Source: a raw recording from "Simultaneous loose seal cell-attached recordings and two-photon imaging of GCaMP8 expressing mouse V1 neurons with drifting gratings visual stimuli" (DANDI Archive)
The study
The authors image layer 2/3 of primary visual cortex in lightly anaesthetised mice expressing one green calcium sensor (jGCaMP8s/m/f, jGCaMP7f or XCaMP-Gf) by AAV, while a loose-seal pipette records one neuron's spikes, to test how quickly and sensitively each sensor reports action potentials.

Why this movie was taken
It is one of many such recordings, not chosen for what it shows. Male mouse, jGCaMP8f (brighter when calcium rises) in cell bodies and neuropil, logged depth 100 µm. Top: fluorescence, fixed contrast. Bottom: dF/F against each pixel's 25th percentile, smoothed, black -8.1%, white +48.6%. The recorded pyramidal neuron is about 39% from left, 46% from top of each panel. Pixels 0.39 µm. Imaged at 122 Hz, 30 raw frames averaged per frame (about 0.25 s), so fast kinetics are blurred; motion-corrected by the authors, bleaching uncorrected. Full-field gratings (1 Hz) drift for 2 s from 1.7 s and every 4 s after, directions in order: 225, 270, 315, 315, 90, 180, 225, 45, 135, 315, 135, 180, 135, 45, 45°. Pipette spikes (approximate): 14.9, 16.4, 25.7-25.9 (4), 42.0, 42.4-42.9 (5), 58.7, 59.0, 59.5 s.

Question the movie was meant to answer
Does fluorescence in the recorded neuron, other cell bodies or neuropil change with the gratings or the recorded spikes, and if so where and when?

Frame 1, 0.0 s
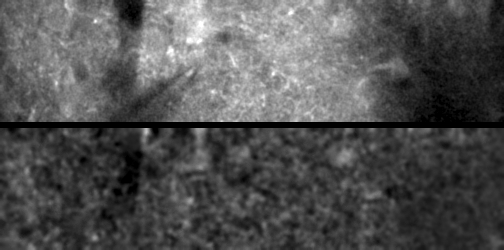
Layer 2/3 of visual cortex is close to rest here: no grating has appeared yet, and no spike is logged for the recorded neuron until 14.9 s. Pyramidal cell bodies sit in a felt of dendrites, axons and boutons (the neuropil), and jGCaMP8f expressed in both gives that felt its fine bright grain. Dark bands and the shaded far side, where little sensor signal emerges, are probably blood vessels and their shadows. The dark oblique shaft ending beside the recorded neuron is probably the pipette.

Normally, thalamic and cortical inputs depolarise these cells; a spike opens voltage-gated calcium channels, calcium binds the sensor and fluorescence rises, then falls as calcium is buffered and pumped out. Neuropil pools many processes, so it can respond to a grating even while this cell stays silent. Drifting gratings will test that visual drive and its direction preference, while the pipette tests whether single spikes or bursts are visible.

For now dF/F is low and patchy, without a field-wide rise. One soma-sized patch in the upper right-centre tissue is modestly raised, possibly spontaneous activity. Paired bright and dark edges along the vessel more likely reflect slight tissue displacement than calcium.

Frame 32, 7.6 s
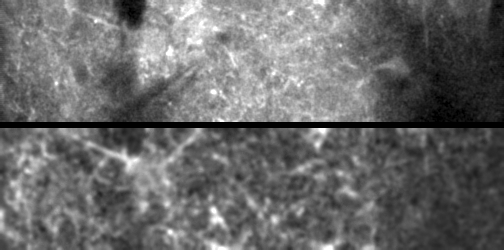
Neuropil becomes active during the second grating (270°, 5.7-7.7 s). It is near 2-4% until 5.7 s, climbs from about 6.1 s and holds at roughly 10-17% above baseline to 7.6 s, when branching processes and small puncta stand out. The 225° grating brought two brief, smaller rises (8-9% at 2.2 s, 9-11% at 3.4 s), and calcium fell below baseline by 3.9 s, just after it ended. Visual input releasing synaptic and spike-driven calcium entry fits this, but neuropil also rose to 7-8% at 1.2-1.5 s, before any grating, so spontaneous network activity under light anaesthesia fits too.

Single cells follow their own timing. A compact structure near the shaded side flared at 1.2-1.5 s with an attached process, also before any stimulus. In the blank gap at 4.9-5.4 s a soma about 11 µm from the recorded one lights up with a short process and a long thin neurite while neuropil stays quiet, probably from its own spikes. By 7.6 s two dendrite-like processes converge on a moderately raised soma beside the vessel, probably one cell whose spikes spread back into its dendrites.

The recorded neuron shows no somatic rise, matching its lack of logged spikes; a spot near the pipette tip at 2-4 s may be displacement.

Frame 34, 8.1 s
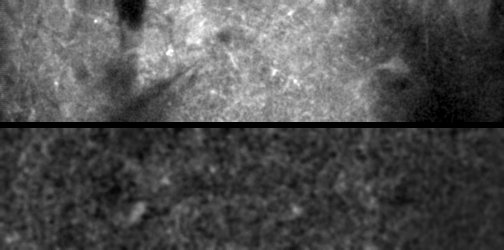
The neuropil's calcium signal collapses as the 270° grating ends at about 7.7 s: branches and puncta bright at 7.6 s are partly dimmer at 7.9 s and nearly all back to background at 8.1 s. Synaptic and spike-driven calcium entry has probably stopped, leaving buffers and pumps to clear the ion. jGCaMP8f releases calcium fast enough not to hide such a drop, though 0.25 s averaging blurs its course. The timing strengthens the case for visual drive, but a spontaneous network episode ending by chance would look similar.

The soma beside the vessel stays modestly raised at 7.9 s, then fades. Its left process stays bright while the right one has largely dimmed, so they may clear calcium differently or belong to different cells, weakening my one-cell reading.

A compact spot within the pipette's shadow flares at 7.9 s and is weak by 8.1 s; its dim baseline makes slight displacement as plausible as calcium. The recorded neuron shows no clear rise, consistent with no logged spikes.

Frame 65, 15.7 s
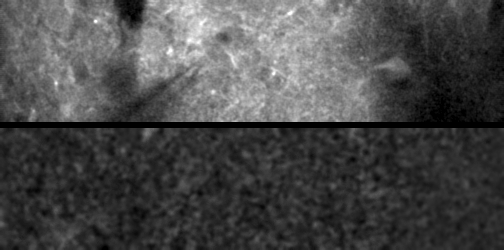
The network now rises and falls largely without regard to the screen, so the case for visual drive weakens. Neuropil rebounds at 8.4-9.1 s, after the 270° grating has gone, and the soma beside the vessel lights again at 8.6 s with both of its processes together, which supports a single cell. At 9.3 s, still in the blank, several thin neurites and the angular soma at the shaded border are raised. Spontaneous network bouts, known under light anaesthesia, probably cause this.

The 315° grating (9.7-11.7 s) coincides with a brief rise at 10.6 s, and a soma in the shaded tissue lights at 10.3 s with two thin processes. Neuropil then sinks below baseline by 11.3 s with the grating still on, and is lowest at 12.3 s. A fresh bout fills the blank at 12.8-13.5 s; the neighbour 11 µm from the recorded cell lights first, at 12.5 s. The repeated 315° is quiet at first and rises only at 15.2-15.5 s, falling as it ends.

A short hooked process near, but separate from, the recorded neuron lights at 12.8-13.0 s and flares alone at 14.5 s, suggesting local calcium entry.

The recorded neuron's first spike, at about 14.9 s, is followed at 15.0 s by a rise of only about 3% beyond what neuropil predicts, within noise, and gone by 15.2 s.

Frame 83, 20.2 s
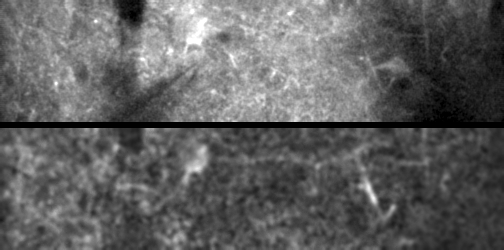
The network fires a strong bout that begins by 19.9 s, within about 0.3 s of the 90° grating (17.7-19.7 s) ending, and is still growing at 20.2 s. Neuropil rises widely, most in the tissue across the vessel from the recorded neuron, while the vessel stays dark, arguing against a general brightness change. A smaller rise at 17.5-18.0 s had already started before the grating appeared, and neuropil was low from 18.2 to 19.4 s with it on. An offset response or a spontaneous bout therefore fits better than sustained drive.

The neighbour 11 µm from the recorded neuron leads: its soma, a short process and a long thin neurite are bright at 19.9 s, before neuropil is high. The same soma and long neurite lit together at 4.9-5.4 s, so they are probably one cell or closely coupled. No recorded-cell spike is logged then. Another branched neurite near the shaded side flares at 19.9-20.2 s, suggesting calcium entry along a single dendrite or axon; a stretch in the shade and a separate punctum, perhaps a bouton or spine, were already raised at 19.4 s.

At 16.5 s, just after the 16.4 s spike, the recorded soma is faintly raised, about 5% beyond what neuropil predicts, and back by 16.7 s. That suits a brief single-spike transient, though one event is close to noise.

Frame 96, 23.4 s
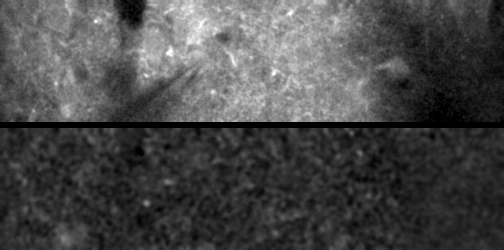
The network bout continues and grows while the screen is blank, then breaks up around the onset of the 180° grating (21.7-23.7 s). Neuropil and many puncta, probably boutons or spines, peak at 20.9 s, the strongest activity so far at about 20-26% above baseline, and stay high to 21.6 s. They drop to about a third by 21.9 s, recover partly at 22.6-22.9 s and reach near-uniform quiet at 23.4 s with the grating still on. A bout that peaks a second after one grating and ends early in the next is likelier to be spontaneous than an offset response; the second, smaller rise could still be visual.

Cells and neurites join at different times. The 11 µm neighbour is still raised at 20.7 s but stands out less as neuropil climbs around it. Ring-like structures across the vessel, perhaps cytoplasm around nuclei, are bright at 20.9-21.2 s, and a hooked neurite in the shaded tissue flares at 20.4-21.2 s. At 21.6 s a soma across the vessel is raised and its tapering end reaches the top of the scale, probably the base of a dendrite. That end is gone by 22.4 s while the soma stays faintly raised to 23.4 s, as expected if a thin process clears calcium faster than its cell body. A neurite along the vessel lights only at 22.9 s.

The recorded neuron shows no clear rise and logs no spikes, so the bout did not make it fire.

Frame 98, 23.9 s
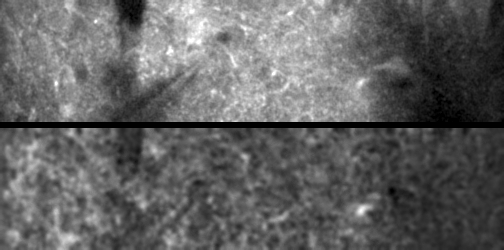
The local network becomes active again almost as soon as it fell quiet, so the lull at 23.4 s was only a pause. Neuropil rises modestly at 23.6 s and clearly by 23.9 s, most in the tissue across the vessel from the recorded neuron, while the vessel stays dark. Many axons and dendrites are probably taking up calcium together. The grating ends at about 23.7 s and the 0.25 s average may straddle that moment, so an offset response is possible again, as after the 90° trial. A new spontaneous bout fits equally well.

Individual elements have their own rhythm. A punctum about 20 µm from the recorded neuron, perhaps a bouton or spine, flares at 23.6 s as it had at 23.1 s, with a dip between, so the same small compartment loads calcium repeatedly. By 23.9 s a compact structure beside the shaded tissue lights up strongly, probably a neurite with local calcium entry. Nearby soma outlines and the pipette edge also change, so slight tissue movement or defocus may contribute.

The recorded neuron shows no clear rise and logs no spike.

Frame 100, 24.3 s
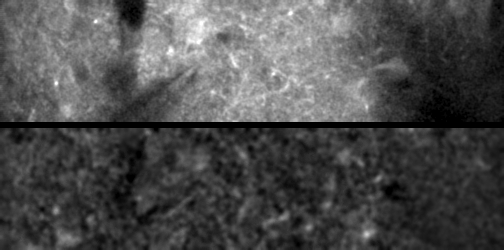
The network bout ends as abruptly as it began: neuropil across the vessel from the recorded neuron is still active at 24.1 s, then falls to near background by 24.3 s. Calcium entry into many axons and dendrites probably stopped together, and buffers and pumps cleared the ion within about one averaged frame. The screen is blank throughout, so this roughly half-second episode suits a brief offset response or a short spontaneous bout equally well.

Single elements follow their own courses. The compact structure beside the shaded tissue has lost its flare by 24.1 s, and a separate spot nearby is bright at 24.3 s. A curved neurite in the well-lit tissue stays raised throughout, so its calcium entry outlasts the bout or clears more slowly. A punctum across the vessel peaks at 24.1 s, but paired bright and dark pipette edges at 24.3 s show some displacement, which could affect such small spots.

The recorded neuron shows no clear rise, matching its lack of logged spikes.

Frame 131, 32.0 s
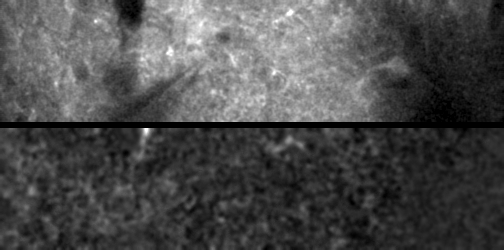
The recorded neuron answers its first burst with a visible somatic rise. Its disc rises to about 18% at 25.8 and 26.1 s, against 11-12% in the surrounding neuropil, and is no brighter than its surroundings by 26.3 s. This fits the four spikes logged at 25.7-25.9 s: calcium from closely spaced spikes summed, then was cleared within about half a second.

The burst falls inside a network bout. Neuropil is already rising at 25.6 s, at or just before the 225° grating (25.7-27.7 s), stays high to 26.6 s, mostly across the vessel, and drops by 27.1 s with the grating on, so it gives little support for sustained drive. Modest activity persists to 28.0 s. Then comes a long quiet from 29.3 to 30.7 s, as deep as that at 12.3 s, which the 45° grating (29.7-31.7 s) does not break for its first second. Neuropil rises to 6-9% at 31.2-31.7 s and wanes by 32.0 s.

One thin neurite beside the vessel, with a bright swelling, perhaps a bouton or dendritic varicosity, flares at 26.6 s, is dark at 27.1-27.8 s and flares again at 28.0 s, so its activity recurs independently of the neuropil. By 32.0 s a short curved neurite lights alone in the well-lit tissue, while the bright vessel edge may reflect slight displacement.

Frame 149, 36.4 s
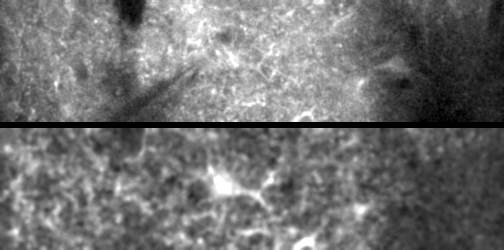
The network fires one of its stronger bouts, close to that at 20.9-21.2 s, in the blank about 0.7 s after the 135° grating (33.7-35.7 s). A small bout also came in the blank at 33.0 s. During the grating neuropil stayed low for almost a second, rose briefly to 9-15% at 34.7-34.9 s, mostly across the vessel, and fell below baseline by 35.4 s with the grating still on. The grating may have driven that brief rise, but not a sustained one. The vessel stays comparatively dark during the bout, arguing against a general brightness change.

At 36.4 s a soma about 9 µm from the recorded neuron reaches the top of the dF/F scale, along with a forked dendrite. It probably fired several spikes that invaded the dendrite and opened calcium channels there. It is not the neighbour active at 20.2 s: that cell, 11 µm away on another side, is faintly raised at 33.7-33.9 and 35.7 s but not above its surroundings during this bout. Several separate neurites brighten too. The delay resembles that after the 90° grating, but several other gratings ended in quiet, so a spontaneous bout is at least as likely.

The recorded neuron stays dark next to its active neighbour and logs no spikes, so this bout did not recruit every cell.

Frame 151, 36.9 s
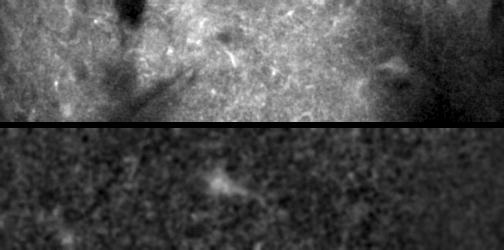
The network bout is ending, and calcium clears from fine processes faster than from the active soma. Neuropil, raised almost everywhere at 36.4 s, drops sharply by 36.6 s and is near background by 36.9 s, so synaptic and spike-driven calcium entry probably stopped across many axons and dendrites together.

The neuron beside the recorded cell lags behind. Its soma still reaches the top of the scale at 36.6 s, while its dendritic fork has already dimmed; by 36.9 s the soma is moderately raised with only a faint trace of dendrite. Thin dendrites have more membrane and pumps per volume, which would explain this order, though further somatic spikes or out-of-focus light could contribute, and clipping hides the soma's early decay.

A small patch across the vessel, clearer at 36.6 s, also outlasts the neuropil. The recorded neuron stays dark beside its neighbour, with no logged spike, so little of the neighbour's signal contaminates it.

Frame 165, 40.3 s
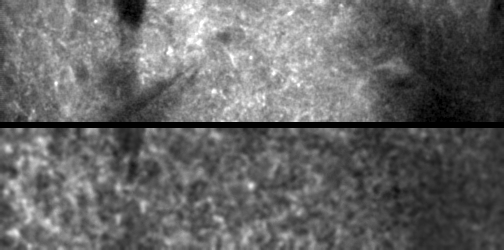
A new network bout begins in the blank after the 315° grating (37.7-39.7 s). During the grating neuropil stays low apart from one brief field-wide rise to 8-12% at 38.9 s, gone by 39.1 s, so there is no sustained drive. Calcium is slightly higher at 39.8 s and clearly raised by 40.3 s, most strongly across the vessel, which itself stays dark. Bouts followed the 90°, 180° and 135° gratings at a similar delay, but the 225°, both earlier 315° and 45° gratings ended in falling or low activity. Offset locking is therefore weak evidence, and bouts recurring every one to few seconds would often land there by chance.

The soma active at 36.4 s is fading at 37.4-37.6 s and near its surroundings by 38.1 s. It is somewhat raised at 40.1 s but does not stand out at 40.3 s, so cells join bouts to differing degrees. A short neurite near the shaded tissue flares at 37.4 s. A punctum about 20 µm from the recorded neuron, probably a bouton or spine, flares at 39.4 and 39.8 s, so local calcium entry there precedes the wider rise.

The recorded neuron shows no clear rise and logs no spike.

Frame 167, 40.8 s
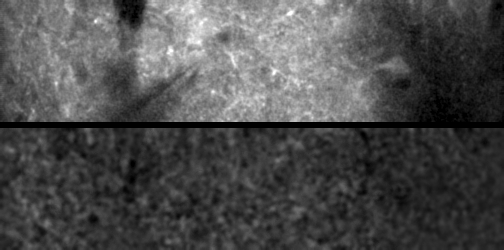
The network bout ends abruptly about a second after the 315° grating went off and before the next one starts. Neuropil is still active at 40.6 s, then drops to near background everywhere by 40.8 s, so synaptic and spike-driven calcium entry probably stopped across many processes together. No stimulus changed at that moment, so the circuit probably ended the bout itself, perhaps through inhibition or a return to a silent state. This fits a short offset response or a spontaneous bout.

Within the bout, individual processes peak late. Across the vessel, a long oblique neurite is patchy at 40.3 s and more continuous at 40.6 s, while a short neurite in the well-lit tissue stands out only then. A punctum beyond the recorded neuron, probably a bouton or spine, also brightens at 40.6 s. All have faded by 40.8 s, as expected for small compartments that clear calcium quickly.

At 40.6 s the recorded soma is a dark disc amid active neuropil, consistent with no logged spike.

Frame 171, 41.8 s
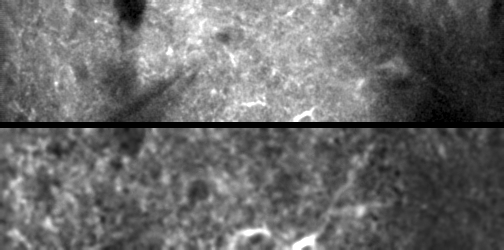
The network starts another bout within a second of the last one. Neuropil is near its minimum at 41.1-41.3 s, rises broadly at 41.6 s, and is higher still by 41.8 s, most strongly across the vessel. The 135° grating begins at about 41.7 s, so the rise seems to start slightly early for visual drive, but averaging may straddle onset. A spontaneous bout that the grating then reinforces is also possible.

Two structures in the well-lit tissue, faint at 41.6 s, flare to the top of the scale by 41.8 s. One forms a bright arc around a darker centre, probably cytoplasm around a nucleus or a neurite skirting a soma. From the other, a long process with a side branch is lit toward the shaded tissue. This is probably a dendrite invaded by spikes from a cell largely outside the view.

The recorded soma stays a dark disc amid active neuropil, just before its first logged spike of this group, at 42.0 s.

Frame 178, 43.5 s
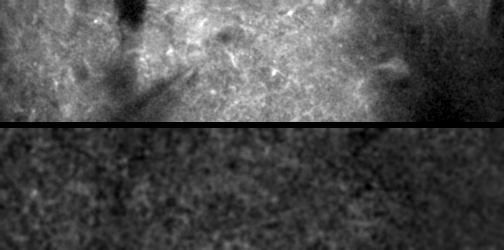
The recorded neuron now gives its strongest somatic calcium signal so far. Its soma is still darker than its surroundings at 42.1 s, despite the single spike at about 42.0 s, but is patchily raised at 42.8 s and a filled bright disc at 43.0 s, at about 24% against 14% in nearby neuropil, fading by 43.3 s. This matches the five spikes logged at 42.4-42.9 s: calcium from successive spikes probably summed before pumps and buffers cleared it. The rise beyond neuropil is somewhat larger than after the four-spike burst at 25.7-25.9 s, and neuropil is dimmer than the soma, so contamination is unlikely to explain it.

The network follows a different course. Neuropil is still high at 42.1 s, drops by 42.3 s, partly recovers at 43.0-43.3 s and is near minimum at 43.5 s, with the 135° grating still on. An onset-linked response fits, but sustained drive does not, and a spontaneous bout remains possible.

The flaring dendrite has largely gone by 42.1 s. A soma about 9 µm from the recorded one, the cell active at 36.4 s, is raised at 42.1-42.3 s and has joined its surroundings by 42.8 s, when the recorded cell takes over. A straight neurite is clearest at 42.8 s, and a punctum, probably a bouton or spine, peaks at 43.3 s, so calcium entry is staggered locally.

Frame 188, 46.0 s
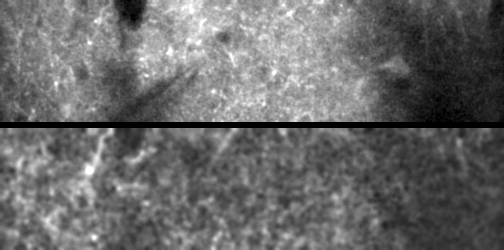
The network runs through two bouts about a second apart, separated by deep quiet. Neuropil rises at 44.0 s and peaks at 44.3 s, mostly across the vessel, soon after the 135° grating ended (about 43.7 s). By 44.8 s it is near its minimum with the screen still blank. This again suits an offset response, but calcium is broadly raised once more by 45.3 s, before the 180° grating starts at about 45.7 s. That second rise is probably spontaneous; the grating may strengthen it by 46.0 s.

Different neurites take part as it develops. A punctum, perhaps a bouton or spine, and an oblique process toward the shaded tissue are bright at 45.3-45.5 s and gone by 46.0 s. A process beside the vessel then lights up, ending in a swelling at the top of the scale, probably a dendrite or axonal varicosity with strong local calcium entry.

The recorded neuron shows no clear rise and logs no spike, so its burst signal has not recurred.

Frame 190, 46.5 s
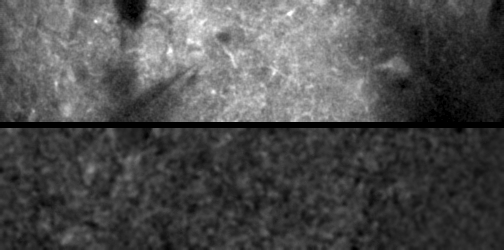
The network bout collapses while the 180° grating is still on (about 45.7-47.7 s). Neuropil dims modestly by 46.2 s, then falls to near its minimum everywhere by 46.5 s, so calcium entry probably stopped across many axons and dendrites together. Since the stimulus continued, the circuit itself probably ended the bout, perhaps through inhibition or a return to a silent state. As in the first 180° trial, activity present before the grating dies out during it, which argues against sustained drive, though a brief boost at onset remains possible.

The bright process beside the vessel fades before its swelling: at 46.2 s the shaft is dimmer while a smaller core stays bright, and by 46.5 s only a faint trace remains. The swelling may hold more calcium or clear it more slowly, although a slight focus shift could exaggerate its loss. The recorded neuron shows no clear rise, matching its lack of logged spikes.

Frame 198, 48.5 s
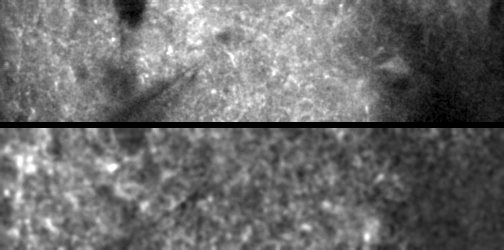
The network restarts in two steps after its deep quiet. At 46.7 s neuropil is at its minimum, then calcium rises modestly at 47.2-47.5 s with the 180° grating still on, dips at 47.7 s as the screen goes blank, and climbs at 48.2 s to a strong bout by 48.5 s, mainly across the vessel. The grating therefore did not simply extinguish activity, as my last note implied. The larger rise, 0.5-0.8 s after offset, again suits an offset response or a spontaneous rhythm.

Thin neurites lead the first step: a curved process in the well-lit tissue and two oblique ones across the vessel light at 47.2 s, probably axons or dendrites recruited before the wider network. By 48.5 s puncta there and a ring beside the vessel, perhaps cytoplasm around a nucleus, are bright, although soma outlines and the pipette edge suggest a slight focus shift that may exaggerate these spots. A structure bordering the shaded tissue stays raised from 47.7 s.

The recorded neuron shows no clear rise, matching its lack of logged spikes.

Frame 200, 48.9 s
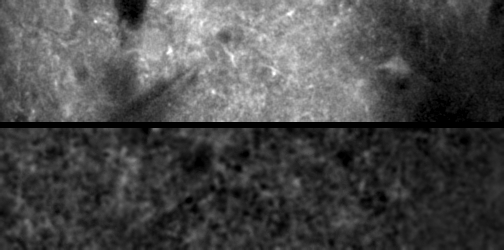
The network bout ends within about half a second, and the screen stays blank throughout. Neuropil across the vessel dims markedly by 48.7 s and is near its minimum almost everywhere by 48.9 s. Synaptic and spike-driven calcium entry has probably stopped, with buffers and pumps clearing the ion. With no stimulus change to trigger it, the circuit probably ended the bout itself, as at 40.8 s. The short episode still fits either an offset response or a spontaneous bout.

As the bout wanes, a punctum beside the angular soma at the shaded border flares to the top of the scale only at 48.7 s, and a short curved neurite lights deeper in the shade. Both have gone by 48.9 s, consistent with brief local calcium entry in a bouton, spine or thin process. Changes in fine structure around that soma suggest a slight focus shift, which could contribute to both flares and to the final darkness.

The recorded neuron shows no clear rise and logs no spike.

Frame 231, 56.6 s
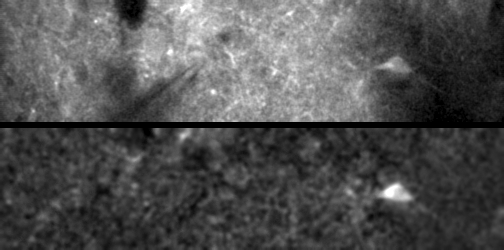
The network's activity around the 135° grating (49.7-51.7 s) starts too early and ends too late to be simply visual. Neuropil rises to 10-14% at 49.4 s, before onset, dips at 49.9 s, then holds at roughly 8-14% from 50.7 to 52.1 s, beyond offset, and is low at 52.6 s. Both earlier 135° trials also contained a rise, but at 41.7 s it likewise seemed to begin slightly before onset, so direction preference is only a hint. After a modest rise at 53.1-53.6 s the 45° grating (53.7-55.7 s) stays quiet.

The angular, probably pyramidal, neuron at the shaded border follows its own course. It is faintly raised from about 49.4 s, jumps to the top of the scale at 53.6 s, at or just before the 45° onset, is still bright at 53.9 s and moderate by 54.1 s, with a low tail to 55.8 s. It reaches the top again at 56.6 s, about 0.9 s after offset. Repeated spiking probably loaded its soma twice, about 3 s apart, while neuropil stayed low. A slight focus shift in this stretch probably adds to the faint steady part, but not to jumps this abrupt.

Other cells join singly: a soma across the vessel lights at 49.7-49.9 s and a branching dendrite flares at 50.7 s. The recorded neuron shows no clear rise and logs no spike.

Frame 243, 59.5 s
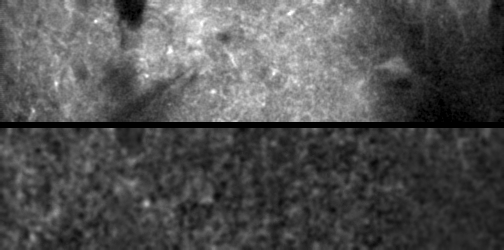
The recorded neuron gives faint somatic rises as it fires its last logged spikes. Its soma is at background at 58.5 s, about 3% beyond what neuropil predicts at 58.8 and 59.0 s, and about 5% at 59.5 s, when a weak patch is visible. Spikes at 58.7, 59.0 and 59.5 s could supply that calcium. Each rise alone is near noise and far weaker than after the five-spike burst, and slight movement at the pipette could contribute.

The angular neuron unloads calcium while neuropil stays low: its soma falls from the top of the scale at 56.6 s to under half that by 56.8 s, then more slowly, and is barely raised by 58.0 s. The outline persists as it fades, favouring real calcium over focus alone; the slow tail may include further spikes. A short neurite nearby flares only at 57.6 s.

The network is near minimum early in the third 45° grating (57.7-59.7 s), then rises modestly by 59.0 s, mainly across the vessel. The first 45° grating also began in deep quiet and saw a modest rise after about 1.5 s, so these trials look alike; a weak delayed response or chance timing of spontaneous bouts would both fit.

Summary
Layer 2/3 neurons take in calcium through synaptic and voltage-gated channels, then buffer it and pump it out; jGCaMP8f reports the balance. Neuropil pools many axons and dendrites, and here it alternated every one to few seconds between quiet and bouts of 8-26%, many collapsing within about half a second. Bouts peaked during gratings (7.6, 46.0 s) and in blanks (13.0, 20.9, 36.4, 40.3, 48.5 s). Deep quiet came with the screen blank (12.3 s) and with a grating on (30.7 s). The vessel stayed darker than nearby neuropil during bouts, arguing against a general brightness change.

Cell bodies joined selectively. One neighbour of the recorded neuron, 11 µm away, lit at 4.9-5.4, 12.5-13.3 and 19.9-20.7 s; a different one, 9 µm away, at 36.4-36.9 s and weakly at 41.6-42.5 s. The angular, probably pyramidal, neuron at the shaded border peaked at 53.6 and 56.6 s. Neurites and puncta flared at staggered times, and some repeatedly, such as the swelling beside the vessel (26.6, 28.0 and 46.0 s).

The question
Largely answered. The recorded soma rose after both bursts: to 18% against 12% in nearby neuropil at 25.8-26.1 s (four spikes), and 24% against 14% at 43.0 s (five spikes). Isolated spikes gave no rise that is convincing alone, but the six frames at or just after them (14.9, 16.4, 42.0, 58.7, 59.0, 59.5 s) average about 4% above what neuropil predicts, more than chance. Low single-spike detection is also known from GCaMP6 population imaging (PMC8060029).

No locking to gratings is seen. Neuropil averages the same with gratings on and off (about 6% across the vessel, 5% near the recorded cell), and its mean course over the 4 s cycle is flat. The same test finds clear locking in another mouse's recording, and here would have found an added 8% step but could have missed 3%. Mean levels were more alike for repeats of one direction than expected by chance, but less clearly once activity before each grating is subtracted, so tuning remains only a hint.

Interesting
1. Neuropil did not follow the gratings, although in other V1 recordings neuropil responds reliably and more strongly under light anaesthesia (PMC5519560). Spontaneous bouts could swamp a weak response, or this patch may be poorly driven by the stimulus. Bouts followed some offsets (20.2, 36.4, 40.3, 48.5 s) but not others, with no average excess worth noting. I am confident that strong locking is absent, not of the cause. Blank sessions, more repeats and simultaneous field-potential recording would separate these.

2. Two neighbours and the recorded cell, within about 15 µm, fired in different bouts: one at 20.2 s, another at 36.4 s, the recorded cell at 25.8 and 43.0 s. Selective inhibition or differing inputs could make membership vary. I am fairly sure of the difference, not its cause. Paired whole-cell recordings during bouts would test synaptic drive.

3. The second neighbour's dendrite dimmed before its soma (36.6-36.9 s), and the angular neuron's soma kept a tail of more than a second after a fast initial fall. Clearance may differ by compartment, or firing may continue. Confidence is moderate: clipping and a slight focus shift interfere. Evoking counted spikes while imaging soma and dendrite at full speed would test this.

